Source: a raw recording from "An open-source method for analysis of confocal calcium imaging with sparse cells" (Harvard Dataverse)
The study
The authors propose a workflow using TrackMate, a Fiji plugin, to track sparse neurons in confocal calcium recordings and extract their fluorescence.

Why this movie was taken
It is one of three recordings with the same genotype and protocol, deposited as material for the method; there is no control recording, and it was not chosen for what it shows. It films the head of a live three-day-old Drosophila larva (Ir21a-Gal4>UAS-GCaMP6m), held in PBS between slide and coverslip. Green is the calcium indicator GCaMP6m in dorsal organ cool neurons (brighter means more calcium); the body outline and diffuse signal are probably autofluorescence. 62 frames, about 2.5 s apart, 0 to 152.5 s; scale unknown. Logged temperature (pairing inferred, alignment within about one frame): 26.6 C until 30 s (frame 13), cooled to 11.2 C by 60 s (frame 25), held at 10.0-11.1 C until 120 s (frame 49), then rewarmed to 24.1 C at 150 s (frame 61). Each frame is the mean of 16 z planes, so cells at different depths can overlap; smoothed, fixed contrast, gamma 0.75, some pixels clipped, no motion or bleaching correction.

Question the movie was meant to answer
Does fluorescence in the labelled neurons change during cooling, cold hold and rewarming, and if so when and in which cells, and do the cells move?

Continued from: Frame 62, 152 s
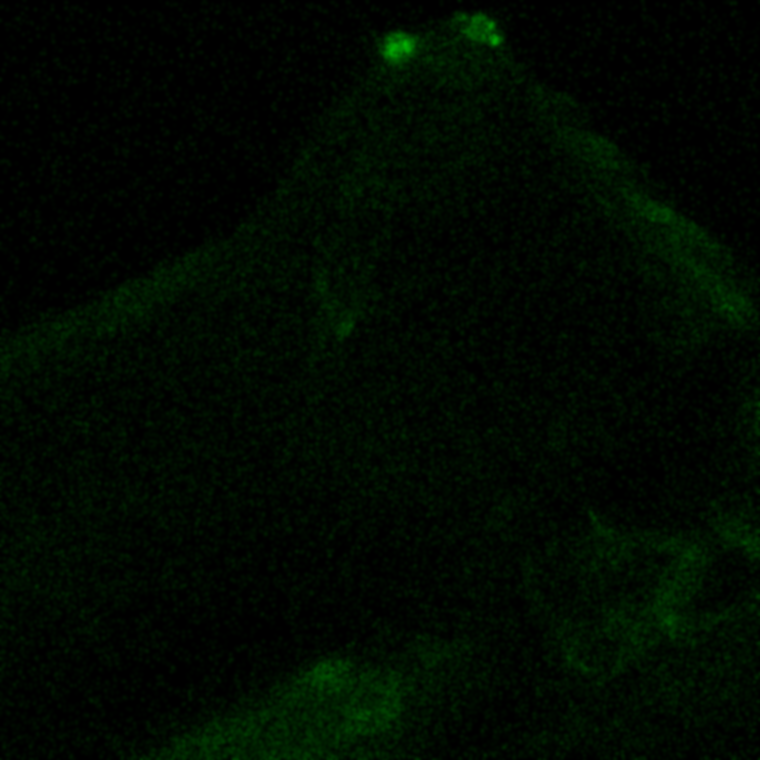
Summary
Dorsal organ cool cells are bipolar neurons whose dendrites end in bulbs inside the head. In other work, cooling opens receptors that need Ir21a, Ir25a and Ir93a (PMC8055001); depolarisation then admits calcium and raises firing, while warming reverses it. In this movie two cells, each with a forward dendrite and a backward axon, held modest or faint GCaMP6m signal at 26.6 °C until 28 s. Both brightened from 30 s, as cooling started, cell bodies first and dendritic bulbs one to three frames later. The first cell reached the display ceiling at 35 s and filled much of its cell body with clipped signal by 38 s; its neighbour stayed dimmer. Calcium stayed high through cooling and into the cold hold, but declined slowly: the unclipped neighbour drifted down from its 38 s peak, faster after about 90 s, to roughly half by 120 s. This is probably slow adaptation, with receptor drive persisting. Both cells dimmed abruptly at 122 s, as rewarming began. The neighbour was back at its warm level by 125 s and the first cell by about 128 s, probably because receptors closed and clearance won; both then fell to about a third of it.

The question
Yes, fluorescence changes in both visible neurons. It rises from 30 s, stays elevated through cooling and the hold with a gradual decline, and falls sharply from 122 s, reaching a floor by about 145 s. The cells drift slowly forward and toward the midline, partly with the whole head, and make brief one-frame backward steps at 57, 90 and 122 s. The first two steps left cell-body brightness almost unchanged and the tip spots do not follow the signal, so movement does not explain the response. The movie answers timing and movement fairly clearly for this larva. It answers only partly for amplitude and adaptation, because of clipping, possible bleaching and depth changes, and for cell number: a faint patch ahead of the neighbour is present throughout but shows no clear response, so a third cool cell stays unconfirmed. Two sister recordings with the same protocol also rise from 30 s and fall from 122 s, but with no constant-temperature or mutant control, temperature as the cause is strongly suggested, not proven.

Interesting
1. Activity outlasts cooling by about a minute, then drops within one frame near the start of rewarming. A subtle decline in a one-minute cool hold and a rapid drop on warming are also reported for these cells (PMC8055001). Residual receptor drive, perhaps a weak steady cold response, may sustain the signal, rather than slow clearance alone. I am fairly sure of the offset, moderately of the cause. Longer holds at several temperatures, electrophysiology and Ir21a mutants would test it.

2. Calcium appears in the cell bodies before the dendritic bulbs, although the bulbs are the probable site of transduction. Voltage-gated entry near the cell body could explain it. My confidence is moderate to low, because tilt matters; faster volumetric imaging would test it. The two cells also differ: the neighbour gains first at 30 s, but the first cell becomes brighter, and the neighbour fades sooner on rewarming. In other work A-type and B-type cool cells differ in activation temperature (PMC11459462), but these two cannot be assigned here. A co-expressed red reference and repeats would help.

3. Both cells end at about a third of their starting signal, although the larva is near 24 °C rather than 26.6 °C, and the first cell falls below its start by 132 s, while still cold. The sister recordings also end below their start. Rising temperature may suppress resting activity. My confidence is low, because bleaching, depth or indicator temperature dependence could contribute. A long warm recovery, constant-temperature controls and a calcium-insensitive reporter would test it.

